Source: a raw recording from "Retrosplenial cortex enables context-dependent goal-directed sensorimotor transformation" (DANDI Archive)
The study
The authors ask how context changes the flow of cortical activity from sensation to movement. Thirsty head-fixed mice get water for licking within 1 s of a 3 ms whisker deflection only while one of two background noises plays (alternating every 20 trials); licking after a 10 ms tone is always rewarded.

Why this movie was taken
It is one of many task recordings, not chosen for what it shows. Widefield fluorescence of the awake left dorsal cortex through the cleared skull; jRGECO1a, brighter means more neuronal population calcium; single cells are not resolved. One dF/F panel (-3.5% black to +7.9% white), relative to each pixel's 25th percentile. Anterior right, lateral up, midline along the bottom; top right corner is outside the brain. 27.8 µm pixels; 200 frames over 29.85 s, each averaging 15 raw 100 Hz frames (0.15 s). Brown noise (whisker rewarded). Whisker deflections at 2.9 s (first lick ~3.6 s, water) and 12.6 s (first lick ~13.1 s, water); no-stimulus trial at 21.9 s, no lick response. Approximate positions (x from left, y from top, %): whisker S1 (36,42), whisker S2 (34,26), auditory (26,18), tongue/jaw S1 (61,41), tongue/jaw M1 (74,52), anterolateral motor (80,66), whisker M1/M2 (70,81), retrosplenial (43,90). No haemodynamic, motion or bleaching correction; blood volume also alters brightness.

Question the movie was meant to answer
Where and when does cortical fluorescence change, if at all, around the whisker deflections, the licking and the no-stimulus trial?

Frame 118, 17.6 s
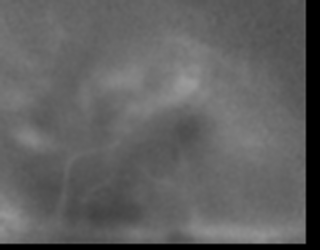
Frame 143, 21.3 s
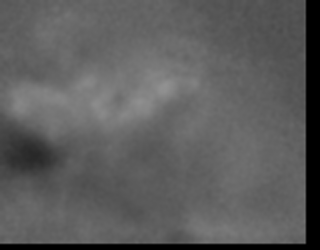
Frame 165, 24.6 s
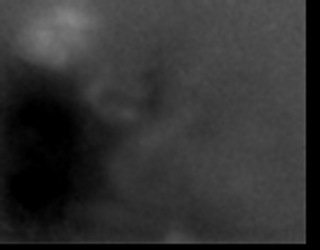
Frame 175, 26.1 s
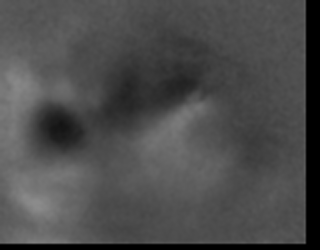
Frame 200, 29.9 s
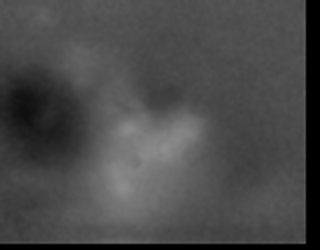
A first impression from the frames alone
Repeated plunge and rebound of visual cortex at 0.3-0.5 s spacing. Seen: posterior cortex goes from strongly active (to 24.3 s) to below the display floor at 24.6 s, then plunges at 25.2, 25.5-25.7 and 26.0 s with partial or near-full recovery between. At 26.1 s a small dark core has active surroundings. Known: awake mouse visual cortex can show roughly 5-Hz bouts. Inference: this may be a local synchronized rhythm in idle waiting. With 0.15 s frames a 4-6 Hz rhythm would alias, so the apparent spacing could be false.

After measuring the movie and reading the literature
Back of cortex dims and recovers repeatedly
In a waiting mouse, calcium brightness over the back of the cortex (the visual area and the adjoining midline strip) collapsed and recovered several times within 1.7 seconds, and such bouts appeared in 3 of 5 calcium recordings but not in the single calcium-insensitive control.

While the mouse waited after an unanswered no-stimulus trial at 21.9 s, posterior cortex was active until 24.3 s and then collapsed repeatedly. The visual-area signal fell from +2.5% to at least -3.4% in two frames and was near the display floor at 24.6, 25.2, 25.5-25.65 and 25.95 s, with incomplete recoveries; the adjoining midline strip rebounded above baseline at 25.35, 25.8 and 26.1 s. Up to 13 mm2 darkened and recovered within a frame. The first reader's description is right.

Bouts of three or more plunges in 2.25 s occur in 3 of 5 calcium clips, at least one from each of three mice, and in 0 of 1 tdTomato clip. The visual area itself qualifies in only 2 of 5; the PB185 bout is in the strip alone. A second clip of this mouse and a second clip of PB175 have none, so the event is intermittent.

The swings are probably neuronal. They reverse within 0.15 s, whereas the control's posterior step never exceeded 1.1%, and a rim movement proxy is unrelated to strip steps in the main clip (r 0.01). One control animal cannot exclude movement in this particular bout: fine structure rose slightly at the largest steps, and rim movement was high at two of five large steps in PB175. Frontal cortex also moves weakly with the bout.

A rhythm is not shown. Spacing is uneven, and turning points in the visual area match white noise (8 of 11, p 0.45; strip 10 of 11, p 0.05). My spectral test could not detect even synthetic 2-4 Hz rhythms. Averaging to 0.15 s can alias spacing but cannot create local swings of this size; it would leave only 30% of a 5 Hz swing, so 2-4 Hz or irregular fluctuation fits better.

"Idle waiting" is not established as a cause. Earlier bouts here follow rewarded licking, and PB175 licked correctly about a second after its bout. Arousal, eye closure and spiking silence are untested, since pupil, eye video and LFP were unavailable.

I found no report of this in the source-paper passages read. The nearest paper opened reports brief 5-Hz voltage bouts shared by V1 and retrosplenial cortex; widefield calcium in task mice shows 3-6 Hz power, largely local spiking, rising with disengagement. What may be new is modest: the depth of the calcium drop and the medial strip recovering ahead of the visual core, seen at hand-picked rebounds only. The 100 Hz frames and face video could settle frequency and state.

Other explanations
Forms (a) and (b) divide the best explanation; (c)-(g) compete with it. (a) Irregular local OFF-like periods without a rhythm: about 45%; for: uneven spacing, partial recoveries, plunges of other regions at other times (S1 7.7 s, anterior 6.8, 27.2 s; S1 at the floor in rec_16213817); against: near-alternation in the strip (p 0.05), not decisive. (b) A true 2-6 Hz alpha-like rhythm, possibly aliased: about 25%; for: published V1+RSC topography; against: no spectral evidence and gain loss at 5 Hz. (c) Movement or focus: about 6%; for: fine structure rises at the largest steps (0.06 to 0.09%), rim proxy ranks 93rd-99th percentile at 2 of the 5 largest strip steps in rec_16213817; against: r 0.01 in the main clip, smooth broad territory, tdTomato moves without posterior plunges. (d) Blood volume: about 2%; posterior step peaks at 1.07% in tdTomato against 3.09%. (e) Illumination or processing: about 2%. (f) Blinks, eye movement or light driving visual cortex: about 15%, untestable without eye video; this would still be neuronal but not spontaneous. (g) Interictal activity: about 3%; no bright spikes seen.

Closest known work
Nearest: PMC12894671 (opened): widefield voltage imaging in awake mice; brief 5-Hz bouts in V1, spontaneous and evoked, with co-occurring oscillation only in retrosplenial cortex. Same: V1+RSC topography, brief bouts. Differs: voltage, resolved frequency, untrained mice, visual stimulus or 5-HT2A agonist. Left as new: only the calcium view of such a bout in a non-visual task, its depth, and the strip recovering ahead of the core. PMC7758730 (opened): widefield GCaMP in task mice; 3-6 Hz power higher before Miss trials, up to 81% of low-frequency signal from local spiking (muscimol). Differs: averaged power, global effect strongest in somatomotor cortex, no single bouts. PMC8018737 (opened): V1 whole-cell 5-Hz oscillations after familiar stimuli; cites spontaneous 3-5 Hz Vm oscillations (Einstein 2017, not opened). PMC11116703 (opened): retrosplenial components prevail in deep anaesthesia, unlike waking. PMC10790627 (abstract only): 4-8 Hz V1-LM synchrony.

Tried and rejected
Against the reading: same-mouse clip has no bout; V fails the 2% rule in the main clip; turning points in V match white noise; fine structure rises with step size (clip-wide r 0.73); weak frontal co-movement; bouts also follow licking. AR(1) spectral test (p 0.29-0.82) discarded: its synthetic positive control failed at 2-4 Hz. Rolling fast-SD bout finder discarded: in rec_16213792 and rec_16213816 it chose slow broad activations. Processing: averaging 15 frames can create false spacing (aliasing) and softens real dips, but cannot create local 3-6% swings; subtracting a per-pixel 25th percentile only shifts the zero; the display floor clips depth; the excerpt holds few bouts, so rate is unknown; projection is not involved.

